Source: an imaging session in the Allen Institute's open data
# Inhibitory cells in visual cortex build a rhythm in the gaps between flashes

A mouse early in its training watched a striped pattern flash 4,802 times in an hour. About two fifths of the inhibitory neurons recorded in its primary visual cortex answered each flash at the same moment from start to finish. Another two fifths developed a different rhythm. In the opening minutes they had little beat of their own, and largely followed the mouse's bursts of running. Twenty minutes later their activity climbed through the blank interval and peaked as the next flash arrived.

Such a climb is known from well-trained mice viewing familiar photographs, and it looks like anticipation. Here it appeared with plain gratings, grew within minutes, and carried on after the mouse had given up on the task. When the flashes finally ended, these cells rose to their highest sustained level of the hour. The simplest reading is that running pushes them up, each flash holds them down, and the balance shifts as the session goes on.

## The circuit and the experiment

Other work divides cortical inhibitory neurons into a few families. Parvalbumin (PV) cells inhibit the cell bodies of excitatory neurons, and somatostatin (SST) cells inhibit their dendrites. VIP cells mainly inhibit SST cells, and so can release excitatory neurons from inhibition. Layer 1 holds further types. In this mouse the calcium indicator jGCaMP8s was targeted to all inhibitory neurons, so the families were seen together but cannot be told apart. Every assignment to a family below is a guess.

The Allen Institute recording covers 489 cell bodies in eight planes, each 400 µm wide, from 38 to 328 µm deep. That spans layer 1 to about the bottom of layer 2/3. Each cell was sampled about 11 times a second. Activity is given as the percentage change from a cell's baseline fluorescence (ΔF/F), after partial allowance for the glow of surrounding fibres, the neuropil.

The mouse, a male of four and a half months, was at the training stage that introduces grey gaps between gratings. A grating appeared for 0.25 s every 0.75 s, and licking when it turned by 90° earned water. The mouse had partly grasped this. For 47 minutes it caught 60 of 93 changes (65%), while licking at 28% of comparable unchanged flashes. In the last 13 minutes it caught 2 of 61, though it kept running and sometimes licked.

It was also impulsive. Premature licks cancelled 804 of 990 trials and postponed the change, so a single grating could repeat for as long as three minutes. Its average speed rose from 9 cm/s in the first five minutes to 33 cm/s in the last ten.

## Two sets of cells take turns

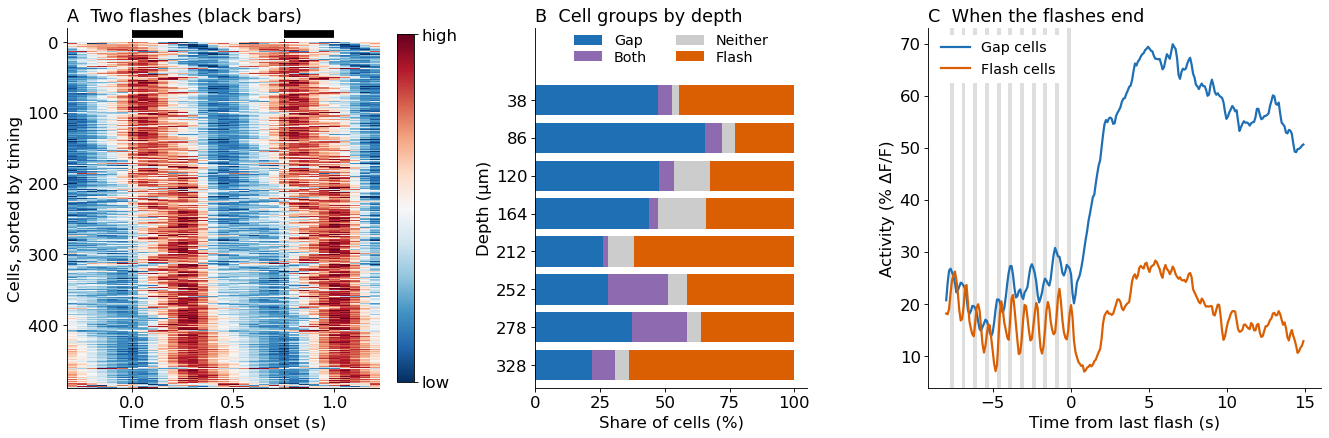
By the second half hour, 200 cells (41%) rose during the flash and peaked about 0.3 s after its onset. I call these flash cells. Another 193 (39%) climbed during the last 0.3 s of the grey interval, then levelled off or fell once the grating appeared. I call these gap cells, and their climb the ramp. A further 53 cells did both and 43 did neither. The names divide a continuum, and the order of timing held in a separate part of the session (panel A).

The mixture changed with depth (panel B). Gap cells made up 52% of cells in the four upper planes, down to 164 µm, and 29% below that. They were commonest at 86 µm, at 66%. Flash cells dominated the deepest plane, at 64%. Gap cells were also slightly smaller, with a median diameter of 12.4 µm against 13.6 µm.

Small, superficial cells that ramp between stimuli resemble VIP cells, which do this between familiar images in the same task (Garrett et al., 2020, eLife), though those in layer 1 may be other types. Flash cells probably include PV and SST cells driven by the local excitatory network. If so, inhibition in the upper layers alternates in kind with every flash, first directed at other inhibitory cells and then at excitatory ones.

## The flashes seem to hold the gap cells down

A cell that predicted each flash might peak at the expected moment and relax if nothing came. The end of the task tested this once, when the screen stayed grey and the mouse ran on (panel C above).

Gap cells climbed straight through the time of the missing flash and kept climbing for about five seconds. From 2 to 12 s after the last flash they averaged 62% ΔF/F. Late in the task, at the same speed of 51 cm/s, they had averaged 23%, and no ten-second stretch of the task had exceeded 43%. Flash cells dipped briefly and then averaged 21%, close to their 17% during the task. The start of the task gave the mirror image. Gap cells fell from 27% to 12% when the flashes began, although the mouse also slowed then.

The ramp of about 4% in each gap therefore looks like the first half second of a much larger recovery, repeatedly cut short. This needs no clock, only a steady drive and a suppression that wears off. It agrees with reports that high-contrast gratings suppress VIP cells (Millman et al., 2020, eLife), and that firing in visual cortex ramps without interruption through an omitted image (Nitzan and Buzsáki, 2025, Science Advances). It rests on a single event, however, and surprise at the blank screen may have added to the surge.

## The gap rhythm builds over the first minutes

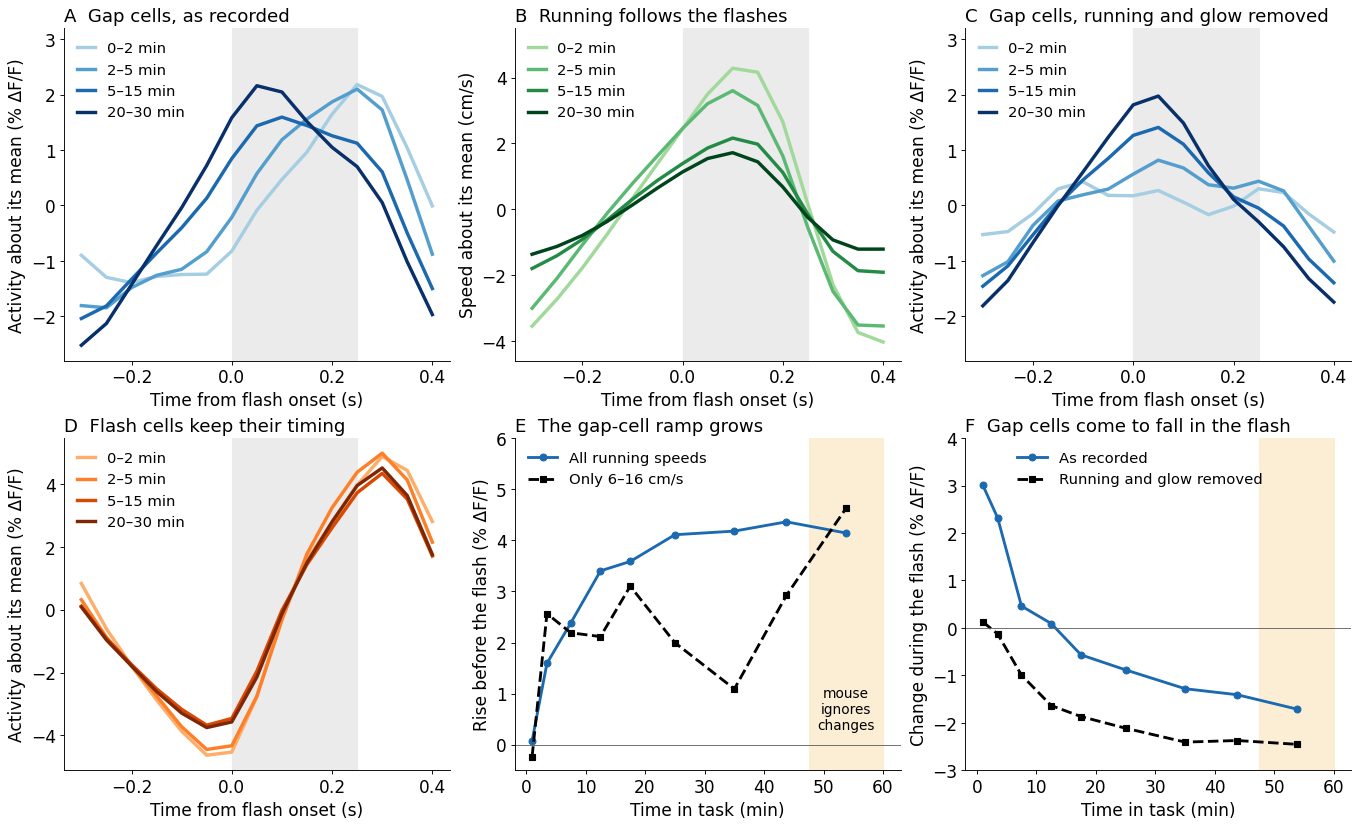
At first, gap cells looked much like flash cells. For five minutes their average fluorescence peaked 0.25 s after flash onset, whereas by minutes 20 to 30 it peaked at 0.05 s (panel A). The ramp was near zero in the first two minutes, 1.0% over the first five, and 4.1% in minutes 20 to 30. It grew in 92% of gap cells. Meanwhile their rise during the flash, initially 2.5%, became a fall of 0.8%. The cells were classified on the second half hour, so these earlier measurements played no part in choosing them.

The early peak need not be a visual response, because the mouse itself moved in time with the screen (panel B). In the first five minutes it sped up through each gap and braked during each flash, swinging on average between 6 and 14 cm/s. By minutes 20 to 30 the swing had shrunk to 3 cm/s. Running accounted for about two fifths of the early rise during the flash, and removing the neuropil's glow in full abolished the rest.

What remains is a rhythm that starts almost flat and deepens (panel C). With running and glow removed, the ramp grew from 1.4% to 3.6%, and a fall of 2.1% appeared during the flash (panel F). Flash cells in the same planes kept their timing (panel D). Their response slipped only from 8.7% in the first ten minutes to about 8%, where it stayed for the rest of the hour.

Faster, steadier running explains part of the ramp's growth. At a fixed 6 to 16 cm/s, the ramp appeared after the first two minutes and then varied with no steady trend (panel E). On 49 early flashes when the mouse ran steadily it was already 4.0%, against 5.6% on similar flashes later. Across 223 pairs of early and later flashes closely matched for running and licking, it rose from 1.4% to 3.3% (p = 0.003). Roughly half of the growth thus survives these controls. It was nearly as large in gap cells whose brightness stayed stable, which argues against a drifting focus.

The ramp did not depend on working for water. At similar speeds it was 5.1% while the mouse performed and 4.6% after it had given up.

Garrett and colleagues found that VIP cells are driven by novel images but ramp between familiar ones, comparing separate sessions. The likeness is only partial, since these gratings were presumably familiar from earlier training and never clearly drove the gap cells. One possible mechanism is that repetition strengthens flash-driven inhibition of gap cells, perhaps from SST cells, which become more active as a grating grows familiar over days (Hayden et al., 2021, Journal of Neuroscience). The steadiness of the flash cells gives this no direct support. A fading excitatory input to gap cells, or a settling of arousal, would serve as well. One session cannot say whether the change is lasting learning or happens afresh each day.

## Running lifts nine cells in ten

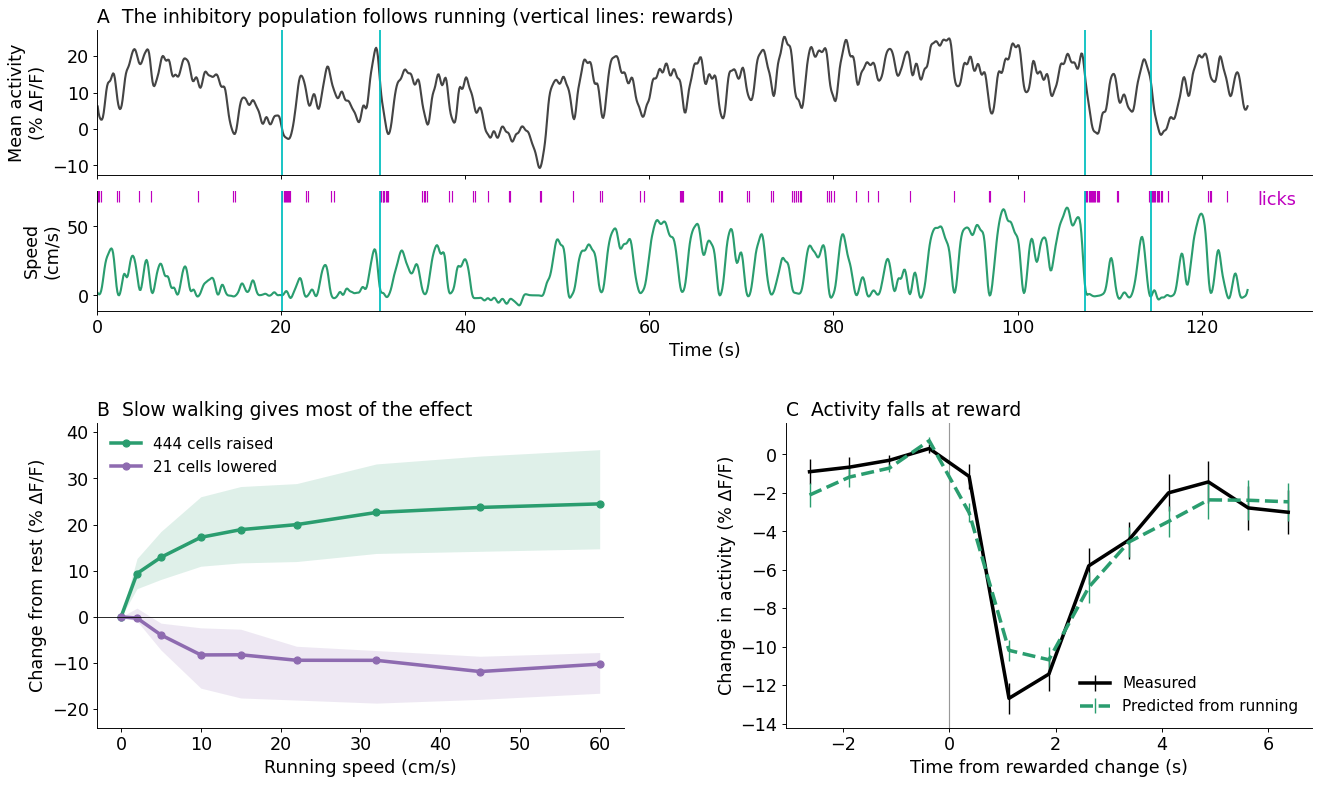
Locomotion moved these cells more than a single flash did. Running raised activity in 444 cells (91%), and in at least 82% of cells at every depth. The median effect of sustained running was 21% ΔF/F, and it was larger in gap cells (25%) than in flash cells (17%). The population followed the mouse's stops and starts with a correlation of 0.70 and a lag of about 0.2 s (panel A).

Most of the effect came at low speed. The median cell gained 9% at 2 cm/s, 16% at 10 cm/s and only 22% at 60 cm/s (panel B). These cells mainly report whether the animal is moving at all.

Running also strengthened both rhythms. The response of flash cells nearly doubled, from 4.0% at rest to 7.7%, and the ramp of gap cells roughly tripled, from 1.3% to 4.4%. A ramp that reflects recovery towards a level set by running should behave this way.

Only 21 cells were lowered by running, 15 of them flash cells. This count depends on the neuropil, ranging from six with no allowance for its glow to about 40 with the glow fully removed. The increases were robust, persisting in 424 cells after full removal.

The textbook account has running excite VIP cells, which then silence SST cells. That predicts a sizeable suppressed group, but here fewer than one cell in ten was suppressed. The result fits the finding that VIP, SST and PV cells all increase their activity with running during visual stimulation (Pakan et al., 2016, eLife). Shared neuromodulatory and excitatory drive is the probable cause.

## Reward brings a lull

After a rewarded change, 447 cells (91%) became less active and only seven became more active. The population fell by 12% ΔF/F one to two seconds after the change and had largely recovered by four seconds (panel C above).

This is unexpected if gap cells are VIP cells. In an auditory task, reward activated most VIP cells across the dorsal cortex (Szadai et al., 2022, eLife). Here 186 of the 193 gap cells fell.

The main reason is that the mouse stopped to drink, slowing from 27 to 3 cm/s. The relation between running and activity at other times predicted 87% of the fall. The match was not perfect: 157 cells fell further than predicted, and 49 stayed above the prediction. A modest reward signal could hide in those 49. In this mouse, though, the net effect of reward on the inhibitory population was a withdrawal of the drive that accompanies running.

## The change is signalled whether or not the mouse acts

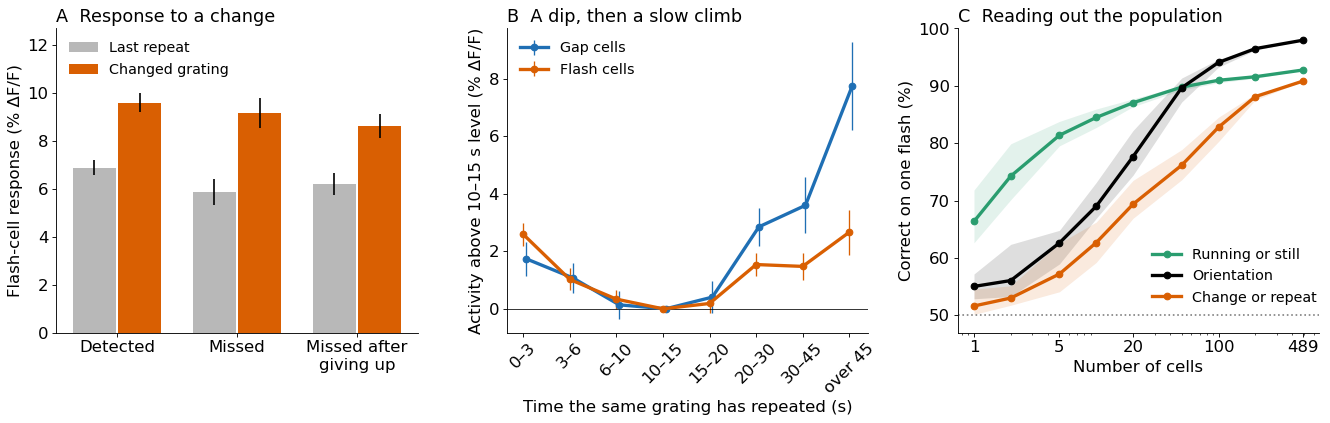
When the grating turned, the mean response of flash cells grew from 6.4% to 9.2%, about two fifths larger than on the preceding flash once running is allowed for. In all, 112 cells responded more to a change and 16 responded less. The likely mechanism is ordinary adaptation. Inputs tuned to the repeated orientation weaken, and the new orientation recruits rested ones.

The extra response was 2.7% on detected changes and 3.3% on those missed while the mouse was working. It was still 2.4% in the last 13 minutes, when the mouse ignored nearly every change (panel A). The value for detected changes is the least certain, because the mouse braked as it responded, and fuller allowance for that raises it to about 4.5%.

The pattern across all cells identified 94% of detected changes, 82% of those missed while the mouse was working, and 78% of those missed after it gave up. It flagged only 3% of repeats. The signal was somewhat stronger on detected changes, but these also followed longer repetition (a median of 24 s against 13 s for misses during work), which itself went with a stronger signal. On most misses, then, the news had reached the inhibitory cells of visual cortex. The failure probably lay further on, in decision or motivation.

## Long repetition raises activity again

The mouse's impatience produced an experiment that a skilled animal would rarely provide, with 36 runs of one grating lasting more than 30 s. With running and licking accounted for, activity declined for the first 10 to 15 s after a change, as adaptation predicts. Then it turned around (panel B above).

Gap cells stood 2.9% above their low point after 20 to 30 s, and 7.7% above it beyond 45 s. Flash cells gained only 2.7% by then. Of 34 long runs that could be compared, gap cells ended higher than they had been at 5 to 15 s in 28 (p = 0.002).

VIP and PV cells are known to grow more active over seconds of sustained stimulation, while most SST cells weaken (Heintz et al., 2022, Nature Communications). This climb may be a slower relative of that effect, with suppression by one particular grating gradually tiring. Its cause is far from secure. Only 16 runs exceeded 45 s, and nearly all long runs began with a reward, so mounting impatience for water is a rival explanation. The level tracked time since the change better than time since the reward, but the two were rarely separate.

## A few cells suffice to report running, and dozens to report the grating

Orientation affected 283 cells (58%), with 153 preferring one axis and 130 the other. Their preferences were weak. The typical difference was about a third of a cell's variation from flash to flash.

Weak preferences added up (panel C above). Judged on stretches of the session not used to set the readout, 20 randomly chosen cells gave the orientation of a single flash correctly 78% of the time, where chance is 50%. Fifty cells reached 90%, and the whole population 98%. Running was easier to read, with five cells giving 81%. Telling a change from a repeat took about 100 cells to reach 83%.

The overall level of fluorescence took two or three flashes to adopt a new orientation, which might suggest a memory spanning the gap. But the fresh rise on the changed flash already gave the new orientation on virtually every trial. Lingering calcium is enough to explain the delay.

More surprisingly, the cells distinguished gratings rotated by 180°, which share an orientation. For one such pair, 201 cells differed and the population was right on over 99% of flashes. For the other pair, 78 cells differed and accuracy was 82%.

My guess is that the half turn moves the light and dark bars, and that the cells sense which bar covers their part of the visual field. The neuropil gives this some support. Its preference within each pair changed gradually across the imaged patch, as expected of bars laid on a map of visual space. Perpendicular bars should give roughly perpendicular gradients, but the angle ranged from about 35° to 85° depending on which part of the response was measured. Cell bodies followed position only weakly. Although inhibitory cells pool many inputs, these ones may retain information about where the bars fall.

## How far this goes

This is one hour in one mouse, without cell identities, pupil measurements or any record of excitatory neurons. Running here stands for movement and arousal together. Over the hour, 65 cells dimmed by more than a quarter and 135 brightened by more than a third. The focus also drifted by 1.5 to 6 µm, so I do not read those slow changes as changes in firing.

The firmest results are the two alternating rhythms, the near-universal drive from running, and a change signal that outlasts the animal's interest. The result most worth pursuing is the early deepening of the gap rhythm. It suggests that whether an inhibitory cell appears to respond to a stimulus or to ramp before it can depend on which ten minutes of a session one watches, and on how the animal moves in time with the screen.

